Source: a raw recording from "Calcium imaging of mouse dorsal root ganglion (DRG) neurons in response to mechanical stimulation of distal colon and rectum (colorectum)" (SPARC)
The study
The authors image sensory neurons in ex vivo DRGs still connected to the colorectum, to characterise how colorectal afferents respond to mechanical and chemical stimuli and in which ganglia they lie.

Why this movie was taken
It is one of many recordings made across ganglia, mice and stimuli, not chosen for what it shows. It films an L2 DRG of a 17.5-week female mouse (zymosan group); VGLUT2 neurons express GCaMP6f (brighter when calcium rises). "Lyr2" is not explained. The stimulus, read from the file name, is fluid flow along the colorectal lining (mucosal shear); onset times are not recorded. Only a small share of a ganglion's neurons serve the colon. Widefield; 175 frames, one kept in 12 of 2100, over about 35 s (timed from this mouse's other recordings), so brief events can be missed. Scale unknown. Top: fluorescence as deposited, reduced in size. Bottom: same field, aligned, each spot's rise over baseline relative to its surroundings (black none, white 4%), lightly smoothed; it hides field-wide changes, and movement, focus shifts or debris can light it up. Rings or crescents there during tissue shifts are probably dust.

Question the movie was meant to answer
Do any neurons in this ganglion change their calcium signal during the recording with mucosal shear, and if so where and when?

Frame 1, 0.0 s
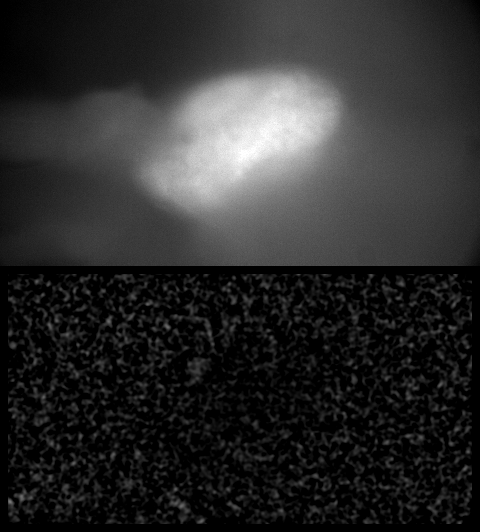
The L2 ganglion holds the cell bodies of sensory neurons whose single axon splits, one branch running to the periphery and the other to the spinal cord. Here it is a bright oval continuous with a dimmer trunk at one end, presumably spinal nerve or root. VGLUT2 neurons, which make up most sensory neurons in mouse DRG, carry GCaMP6f, so the packed somata glow together even at rest, and out-of-focus light blurs their outlines.

Colorectal afferents in upper lumbar ganglia generally travel in the lumbar splanchnic nerves. Fluid shearing the mucosa should open mechanically gated channels in sensitive endings. If spikes follow and reach the soma, voltage-gated calcium channels open and GCaMP6f brightens within a fraction of a second, then fades more slowly as calcium is cleared. Because few L2 neurons serve the colon, a real response should be one or a few isolated somata.

The ganglion now looks mostly quiet: its brightness is resting fluorescence, and the rise map is mainly noise. One faint compact patch inside the ganglion, near the trunk end, could be a neuron with slightly raised calcium, but tissue shift is equally possible. The bent line beside it, at the ganglion's margin, does not resemble a soma.

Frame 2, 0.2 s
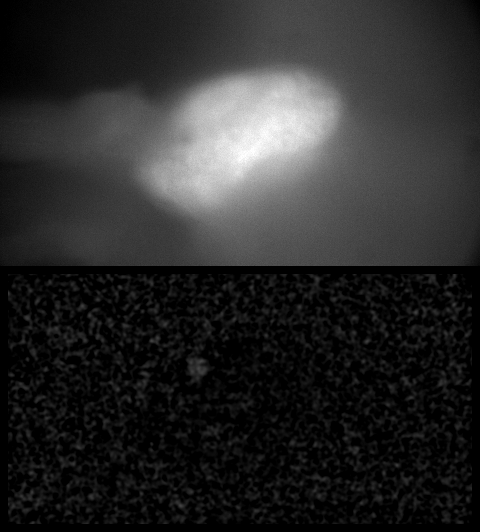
No neuron has yet clearly raised its calcium, and the ganglion still glows at rest. The faint patch noted at the start is in the same place 0.2 s later, a little clearer, while the bent line at the margin has gone. It stands out mainly because the noise around it fell, so this is not a new rise.

The patch measures close to a tenth of the ganglion's length, which is broad for one soma in a ganglion packed with many hundreds of them. Its persistence could come from a slight focus difference, dust or a group of out-of-focus cells. A single neuron still clearing calcium after spikes fired before filming is possible but less likely. Already present in the first frame, it cannot be tied to shear, whose onset is unknown. The other neurons show no isolated rise, so sensory firing, if there is any, is below what can be seen here.

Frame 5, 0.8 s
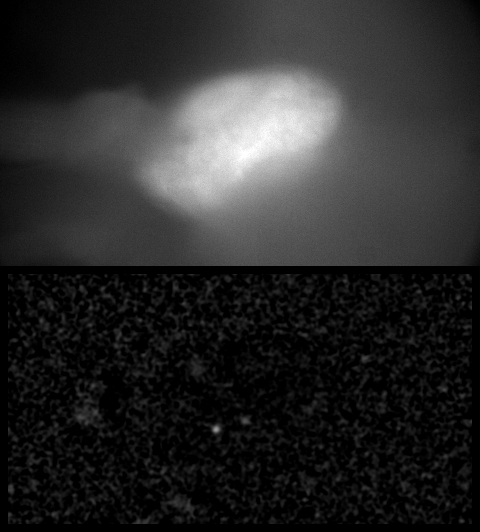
One neuron deep in the ganglion's brightest half, toward the trunk end, is probably firing. A compact, soma-sized spot absent at 0.2 s appears by 0.4 s, is clearly brighter by 0.6 s and highest at 0.8 s. A rise over a few tenths of a second at a fixed place fits spikes reaching the soma, opening calcium channels and brightening GCaMP6f. A second, fainter spot three to four soma widths away shows only at 0.8 s, so it remains provisional.

Broad, hazy patches emerge over the trunk and outside the ganglion, where there should be few or no somata, so they probably reflect slight movement or focus change there. The ganglion itself holds its position, which makes movement an unlikely cause of the compact spot. The earlier wide patch is fading but still visible, and at more than twice the new spot's width it looks more like dust or focus change than one neuron. Shear could drive the new rise, but spontaneous firing could too.

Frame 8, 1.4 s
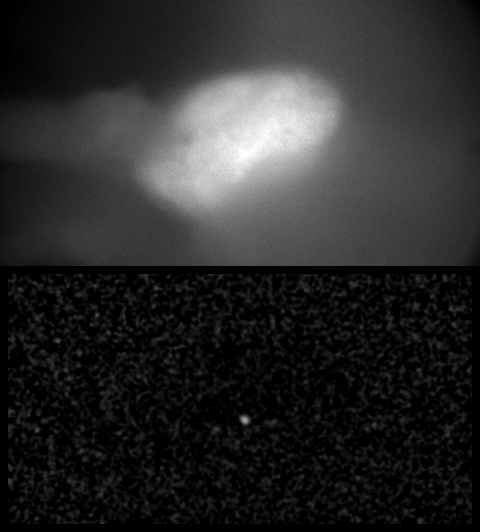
Two neurons in the ganglion's brightest part, three to four soma widths apart, now show staggered calcium transients. The first fades in place from 0.8 s and by 1.4 s keeps only about a third of its rise, so it probably fired briefly and is clearing its calcium. The provisional second spot is now a convincing soma: it brightens through 1.0 and 1.2 s and is still high at 1.4 s. Both are visible together at fixed positions, so this is not one drifting particle, and the second keeps rising while the wide patch nearer the trunk vanishes, which argues against a focus artefact.

The stagger is roughly 0.4 s. Even slow C fibres should cover the few centimetres from colon to ganglion in about a tenth of a second, so conduction delay alone probably cannot explain it. Shear reaching separate receptive fields in turn, different thresholds, or independent spontaneous firing remain possible. No other neuron clearly responds.

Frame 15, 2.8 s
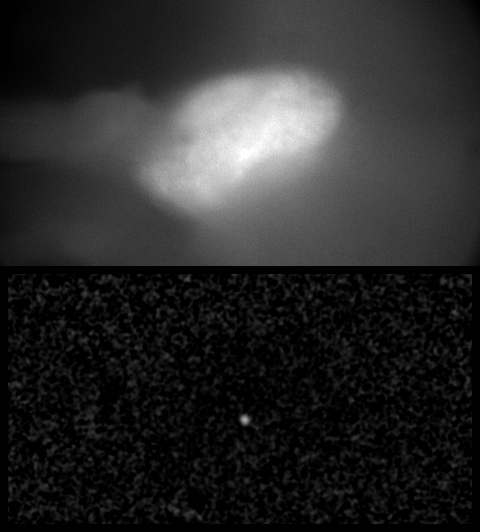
The second neuron is probably still firing. Its soma stays bright and fixed in the ganglion's brightest part from 1.4 to 2.8 s, with only a slight dip near 2.2 s. After a short burst, GCaMP6f in a soma would usually be dimming over such a time, so repeated spikes are probably topping up its calcium. Slow clearance or release from internal stores could also hold it up, and frames 0.2 s apart cannot resolve individual spikes.

The first neuron, partly cleared at 1.4 to 1.6 s, brightens again at 1.8 s to about half its earlier peak and then fades into the noise by about 2.4 s. The spot sits where that cell fired before and stands clear of the noise, so a brief second discharge is likely. The two neurons therefore differ in how they fire: one sustained, one intermittent. Sustained firing could suit a slowly adapting afferent under continuing shear, but ongoing spontaneous activity would look the same. No other soma responds convincingly.

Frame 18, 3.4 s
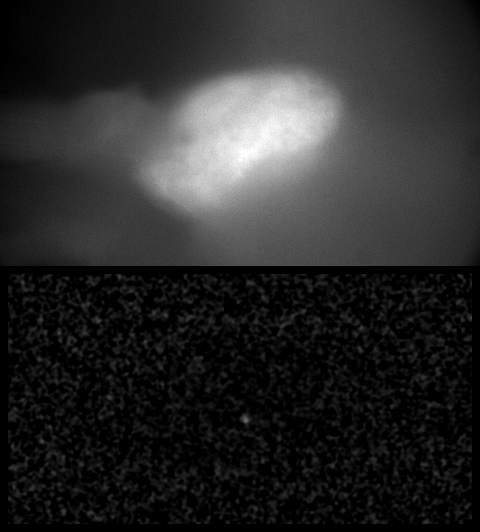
The second neuron has probably slowed its firing, and its soma is clearing part of its calcium load. Its spot, still strong at 2.8 s, weakens step by step through 3.0 and 3.2 s and keeps about half its rise at 3.4 s. With fewer spikes, calcium entry falls behind the pumps and exchangers that export calcium and the stores that take it up, so GCaMP6f dims. The ganglion stays in place and in similar focus, so a focus shift is a less likely cause.

Halving in about 0.6 s suggests that this cell does not hold calcium for long by itself, so its plateau from 1.4 to 2.8 s probably needed continued entry, or release from stores. Firing may be slowing through adaptation, a drop in shear or the waning of a spontaneous burst; without stimulus timing these cannot be separated. The first neuron shows no return, and no other soma responds.

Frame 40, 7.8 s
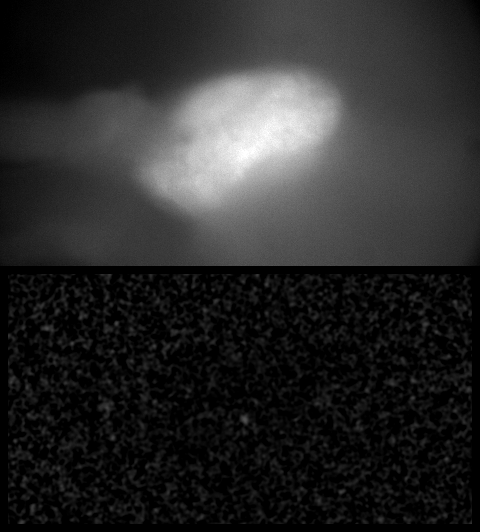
The second neuron fires in separate bursts, clearing much of its calcium between them, and another neuron joins in. The second neuron recovers to a peak near 3.8 s, is almost at baseline by 4.8 s, peaks again near 5.6 to 5.8 s, sinks by 6.4 s, is brightest at 7.0 to 7.2 s and keeps under half that rise at 7.8 s, always in the same place. Each return needs fresh calcium entry, most simply from new spikes.

A trunk-side neuron, about five soma widths from the second neuron, gives two small transients, near 4.4 s and near 6.0 s, each over within about a second. In similar mouse ganglia GCaMP6f resolved single spikes at low rates (PMC6513768), so each could be one or a few spikes. Both come while the second neuron is falling, so one tissue shift cannot explain the two cells, and a shared drive would have to reach them at different times.

Pulsing flow, colonic contractions tugging on the endings, or intrinsic bursting could produce such repeats. The first neuron shows no convincing return.

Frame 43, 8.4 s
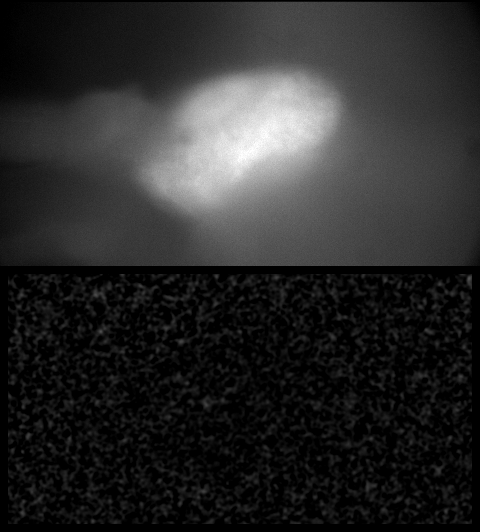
The trunk-side neuron fires another brief transient while the second neuron finishes clearing calcium. Its compact spot appears at 8.0 s, is clearest at 8.2 s and is fading by 8.4 s. The second neuron, still visible at 8.0 s, is barely there at 8.2 s and gone by 8.4 s. This quick transient could come from one or a few spikes. The cell lies about three soma widths from the first neuron and five from the second, so it is a third cell.

The whole preparation, ganglion and trunk together, begins to shift back and forth at about 7.8 to 8.0 s, after holding still until then, by up to about a tenth of a soma's width. A displacement also starts 4 to 8 s into other shear recordings, so this may mark flow starting, though that is a guess. The trunk-side cell gave transients of similar size while the tissue was still, so movement is an unlikely source of its spot. Its rise as the other cell falls does not suggest one synchronous drive. The rest of the ganglion shows no convincing response.

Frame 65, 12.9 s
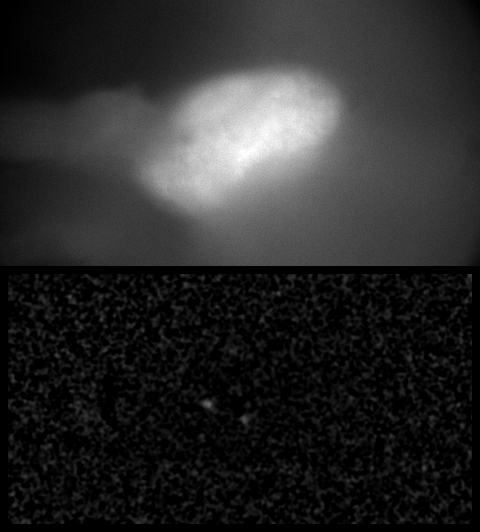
The trunk-side neuron is now firing repeatedly, in a run of short bursts. Its soma is clear near 9.9 to 10.1 s, lost in the noise at 10.7 s, clear again near 11.1 to 11.3 s, down at 11.7 s, up at 12.1 to 12.3 s and brightest at 12.9 s. The last rise starts before the previous calcium load has cleared, which suggests closer-spaced spikes. The second neuron is mostly quiet, with a small rise near 10.9 s, and climbs from 12.1 s to a modest rise by 12.7 to 12.9 s.

Both somata are raised together at 12.9 s, which leaves a common drive possible. A shared push such as shear or a colonic contraction could recruit both, but the trunk-side cell was already firing and spontaneous bursts can overlap by chance. The tissue keeps shifting back and forth by about a tenth of a soma's width, faster than the frames can follow. These rises do not track that shift, so it is an unlikely cause of them. A wider, weak spot near the ganglion's edge, clearest at 10.9 s, remains provisional.

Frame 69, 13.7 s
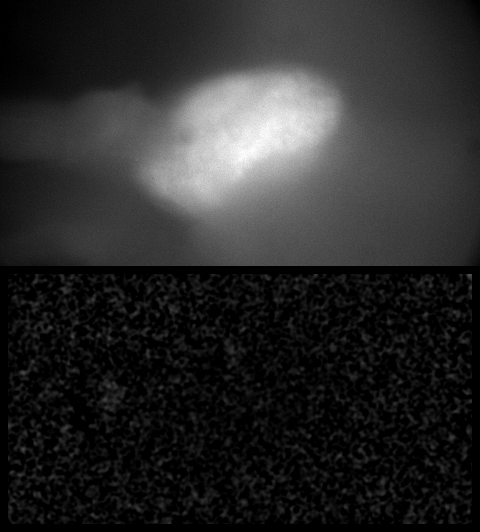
Both firing neurons have probably stopped spiking, and their calcium is falling back toward baseline. The second neuron, raised at 12.9 s, is nearly lost in the noise by 13.1 s; the trunk-side neuron dims through 13.1 s, is faint at 13.3 s and near baseline by 13.5 s. Ending at different times fits two cells whose bursts merely overlapped, though one shared push could also end this way if their thresholds or adaptation differ. The second neuron's drop is quicker than its stepwise fade near 3 s. It had a smaller load to clear, and continuing tissue shifts may have hastened the apparent fall.

The provisional spot near the ganglion's edge is visible at 13.3 and 13.5 s and blurs by 13.7 s. It is wider than the firing somata and has hovered at a weak level for seconds, without the quick rise and decay of a calcium transient. An edge or focus effect is therefore at least as likely as a neuron. No other soma convincingly responds.

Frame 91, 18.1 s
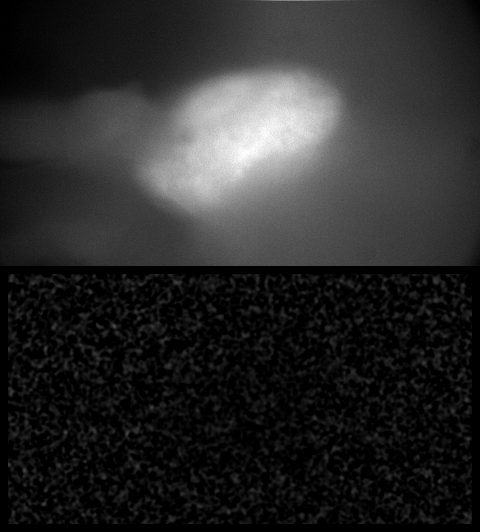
The firing neurons are mostly quiet over these four seconds, and their calcium has probably settled near baseline. The clearest discharge is a small one in the second neuron: its soma rises at 16.5 s, is clearest at 16.7 s, fades at 16.9 s and is gone by 17.3 s, in the place where it fired before. A weaker rise at about 17.5 to 17.9 s may be another. One or a few spikes could account for each. The trunk-side neuron, active just before, stays silent throughout.

The tissue keeps shifting back and forth until about 16.8 s and then settles, slightly displaced from where it lay at the start of the recording. The provisional spot near the ganglion's edge shows weakly until about 15 s and then fades, still without a transient's shape.

This lull could mean that the endings had adapted, that shear was weaker, or simply that intermittent spontaneous firing had paused. By 18.1 s no neuron stands out.

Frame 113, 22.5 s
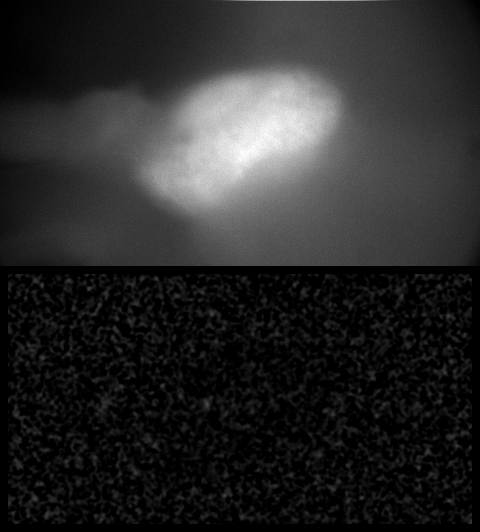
The second neuron resumes firing in two strong bursts. Its soma, at baseline at 18.1 s, is bright from 18.9 to 19.7 s, falls to less than half at 20.1 to 20.3 s, is bright again from about 20.7 to 21.7 s, and is gone by 22.3 s. The dip means much of the calcium was cleared in between, so the second rise needed fresh entry, probably from new spikes. The tissue now moves little, so movement does not explain the pattern.

The first neuron shows a small rise at 18.3 and 18.5 s, just before the second begins. It is faint but compact and in its old place, so it probably fired a few spikes. As at the start of the recording, it leads the second neuron by about half a second, but two cases could be chance.

Restarting argues against lasting adaptation as the cause of the lull. Renewed or pulsing shear, contractions or intrinsic bursting could all do this. The trunk-side neuron stays silent through both bursts, then gives a small transient at 22.3 to 22.5 s as the second neuron clears, so their overlap near 12.9 s was not a fixed pairing.

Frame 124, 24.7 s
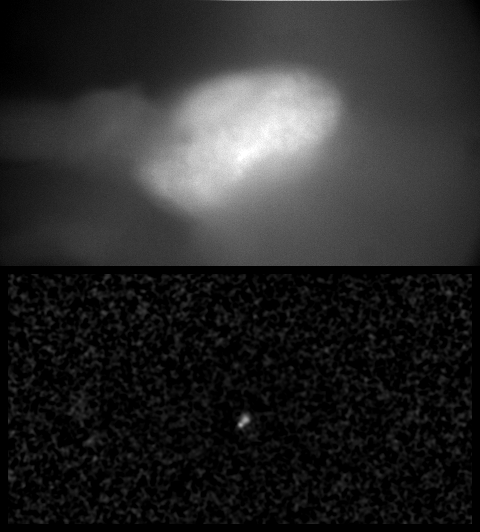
The second neuron is firing again, with a second round of spikes starting before its calcium has cleared. Its soma, at baseline at 22.5 s, is rising at 22.9 s, high at 23.1 to 23.5 s, dimmer at 23.9 s, then brighter to a peak near 24.5 s and only slightly lower at 24.7 s. Unlike the dip near 20.3 s, this one is shallow, so fresh calcium entry probably adds to what remains. The ganglion is nearly still, so movement is an unlikely cause.

From 24.3 s the signal gains a second lobe on its trunk-facing side, which keeps climbing to 24.7 s while the second neuron passes its peak. That separate time course favours another small cell pressed against the second neuron over uneven signal in one soma. It is not the first neuron, which lies about three soma widths farther toward the trunk and stays dark.

The trunk-side neuron, cleared by 22.9 s, fires again near 23.9 s in a short transient. Its timing differs from the second neuron's, so a single drive shared equally is unlikely, though shear could still contribute.

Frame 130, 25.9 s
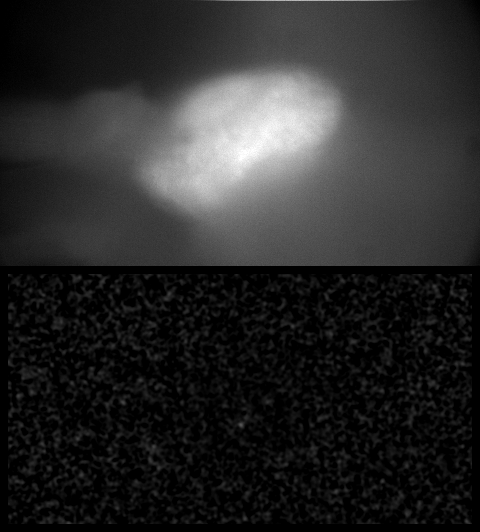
The second neuron has probably stopped its burst and is clearing calcium. Its soma is still bright at 24.9 s, drops clearly by 25.1 s and is faint by 25.3 s. That takes about half a second, which fits calcium entry nearly ceasing while pumps, exchangers and stores take over.

The small neighbour on its trunk-facing side also falls between 24.9 and 25.3 s, but only to about half, and then holds a weak, steady rise to 25.9 s while the second neuron sinks toward the noise. The remaining spot is narrower than the second neuron and centred most of a soma width away, so a separate small cell with its own low activity or slower clearance is likely. It cannot be the first neuron, which lies well apart. Uneven residual calcium in the second neuron is less likely, because that cell's own signal has nearly gone.

A diffuse patch at the ganglion's trunk end looks more like movement or dust than a firing cell. The trunk-side neuron shows no convincing transient. The burst's end could reflect falling shear or intrinsic firing stopping.

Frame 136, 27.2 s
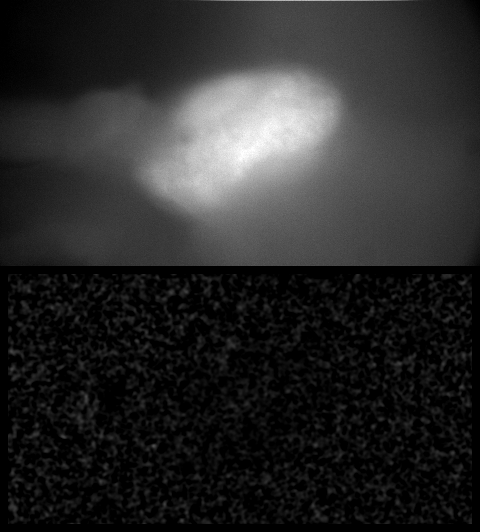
The small cell pressed against the second neuron probably kept firing at a low rate after that neuron's burst ended, then stopped. Its spot stays compact and in place from 25.9 s and even brightens slightly to 26.6 s, weakens at 26.8 s and is lost in the noise by about 27.0 s. Residual calcium should only have declined, as the second neuron's did within half a second; holding steady and then rising a little suggests continued calcium entry. This strengthens the case for a separate neighbour, although the signal is weak and store release in part of one soma could look similar.

The diffuse patch at the ganglion's trunk end fades by 26.6 s. By 27.2 s broad haze beside a dark area lies over the trunk, a pairing that suggests slight movement or focus change there. No neuron now stands out, but such pauses have ended before, so this does not show that shear stopped.

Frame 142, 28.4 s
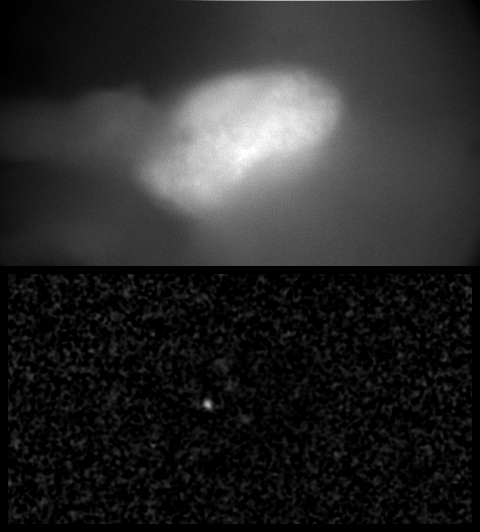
The trunk-side neuron is probably firing again, this time in a burst that is still building. Its soma is lost in the noise at 27.6 s, faint at 27.8 s, compact at 28.0 s and brighter at each step to 28.4 s. A climb over about 0.6 s suggests several spikes, each letting in calcium before the last load is cleared. This contrasts with its small, quick transient near 8.2 s and resembles its build-up before 12.9 s.

The trunk haze and its dark partner peak near 27.4 to 27.6 s and are almost gone by 28.0 s, so movement cannot easily explain the spot's continued rise. A contraction that moved the tissue and then stretched the ending is possible, but haze has come and gone before without this cell firing.

A faint spot in the ganglion's brightest part, near the second neuron and its neighbour, shows at 27.6 and 27.8 s and remains weak at 28.4 s. It may be low-rate firing there, but if one drive reaches these cells, they respond very unequally.

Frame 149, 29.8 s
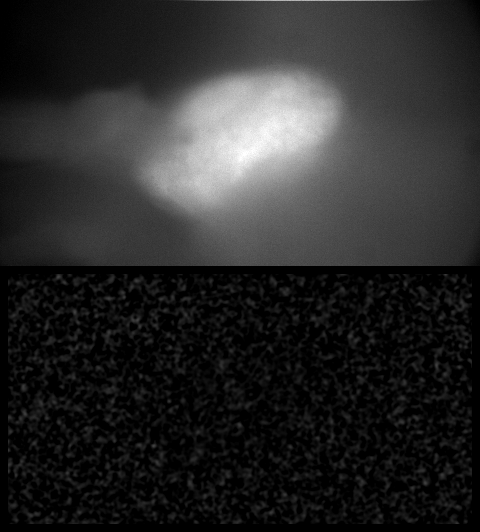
The trunk-side neuron has probably stopped firing and is clearing its calcium. Its soma is only slightly dimmer at 28.6 s than at 28.4 s, then falls to about half by 29.0 s and is lost in the noise by 29.4 s. The stepwise fall over about a second fits calcium entry ending or dropping sharply while pumps, exchangers and stores remove the load. The ganglion barely shifts, so a focus change is an unlikely cause.

The small cell pressed against the second neuron shows again at 29.0 to 29.2 s and then sinks toward the noise. It appears after the second neuron's own faint signal of 28.4 s has gone, and in the place where the neighbour glowed before, so it is probably that cell firing a few spikes.

By 29.8 s no soma stands out. The trunk-side neuron has again fired a strong burst without a matching one from the second neuron, which suits independent spontaneous firing or shear reaching separate endings.

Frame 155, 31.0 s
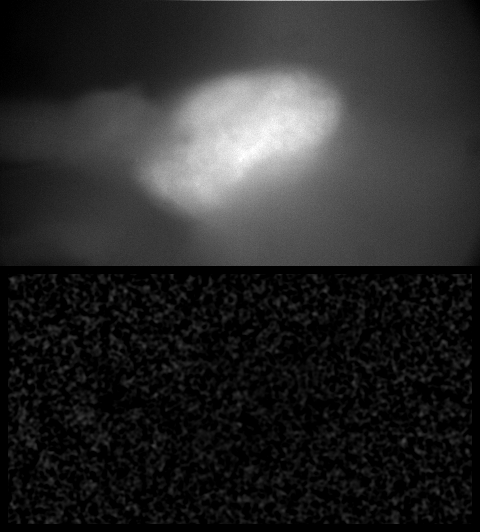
The firing neurons are all quiet, with calcium at or near baseline, while the whole ganglion slips back to about where it lay before 8 s. That return takes about half a second around 29.8 to 30.2 s. If the displacement was caused by fluid flow pressing on the preparation, flow may have just stopped; no stimulus record confirms this.

No convincing soma-sized rise appears between 29.8 and 31.0 s, either at the trunk-side neuron or at the second neuron, and the close neighbour shows at most a flicker near 30.8 s. The trunk-side neuron's calcium therefore stays cleared for over a second after its last burst. With frames 0.2 s apart, a sizeable burst would probably have been caught, but a lone spike could be lost in the noise. The slip itself excites no visible discharge in these cells.

A weak haze over the trunk, beginning near 30.8 s and paired with a darker area by 31.0 s, probably marks another slight movement there. So far no cell has fired with it.

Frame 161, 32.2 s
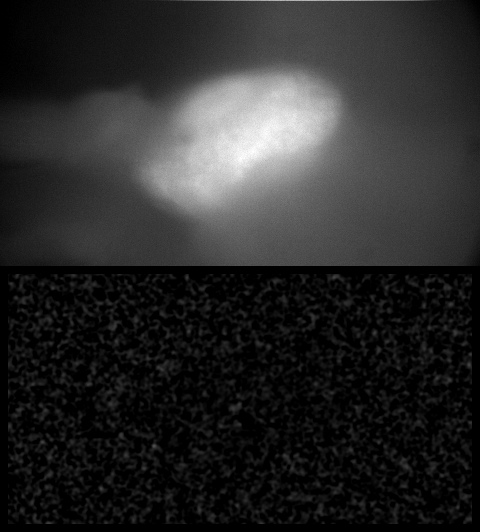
The known firing neurons remain quiet, with no transient in the trunk-side neuron, the second neuron or its close neighbour. A very small source at the ganglion's trunk-end margin stands out instead. It is visible at 31.0 s, clearest near 31.6 to 31.8 s and slightly weaker by 32.2 s, always in the same place. It was already visible at 28.4 s and has strengthened gradually, without the sharp rise and decay of calcium entry, and it is smaller than the main firing somata. A fixed speck or edge slowly exposed as the surrounding fluorescence dims is more likely than a spiking neuron. It is not the provisional edge cell noted earlier, which lies on the opposite side of the ganglion.

The trunk haze clears by 31.4 s without a burst like the one the trunk-side neuron fired after the earlier haze, which weakens the idea that tissue movement reliably drives that cell. Faint paired spots at 32.2 s lie away from every known soma, beside a dark patch, so they are probably not the start of a burst.

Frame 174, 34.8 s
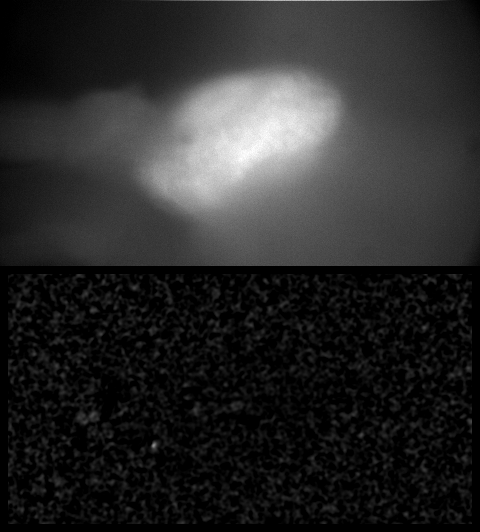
The known firing neurons stay quiet almost to the end of the recording. The faint paired spots of 32.2 s are gone by 32.6 s, so they did not begin a burst. The trunk-side neuron may rise very weakly near 34.0 s, close to the noise. At 34.8 s weak patches appear in the ganglion, but they lie beside the trunk-side and second neurons rather than on them and coincide with haze and a dark area over the trunk, so slight movement is the likelier cause.

The tiny source at the trunk-end margin persists in place from 32.2 s without a transient's rise and decay, dims a little near 34.2 s, then brightens at 34.8 s along with that haze. This favours a fixed speck or edge over a neuron.

Overall, the second neuron and the trunk-side neuron fired repeated, mostly unmatched bursts. A separate first neuron fired mainly at the start, and a small close neighbour of the second was active mainly near 24 to 27 s. Few active cells fits sparse colonic innervation, but without stimulus timing, shear-driven and spontaneous firing cannot be separated.

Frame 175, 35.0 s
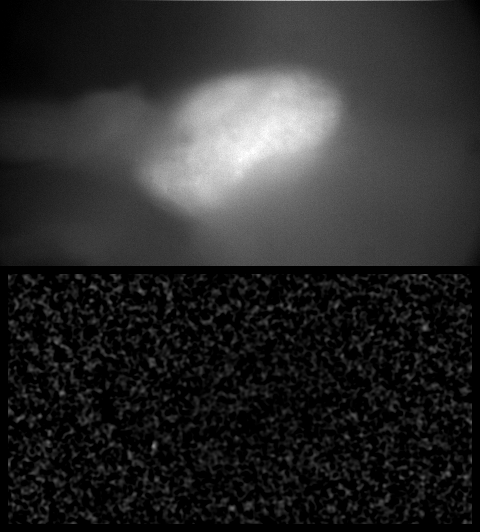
The known firing neurons end the recording quiet, with no calcium rise that stands out. The weak patches in the ganglion at 34.8 s are gone by 35.0 s, together with the trunk haze. Vanishing together within 0.2 s suits a brief tissue movement better than calcium entry, because the bursts seen here took about half a second or more to clear. The noise is stronger in this last frame, however, so a very small remaining rise could be hidden.

The tiny source at the trunk-end margin stays in place, about as bright as at 34.8 s although the haze has gone. Its slow build-up without a transient still suggests a fixed speck or edge more than a firing neuron.

The second neuron's last clear burst was near 24.5 s and the trunk-side neuron's near 28.4 s. The ganglion lies close to where it was before 8 s, so this closing silence could mean that shear had stopped, or that both cells were between spontaneous bursts; the recording cannot say which.

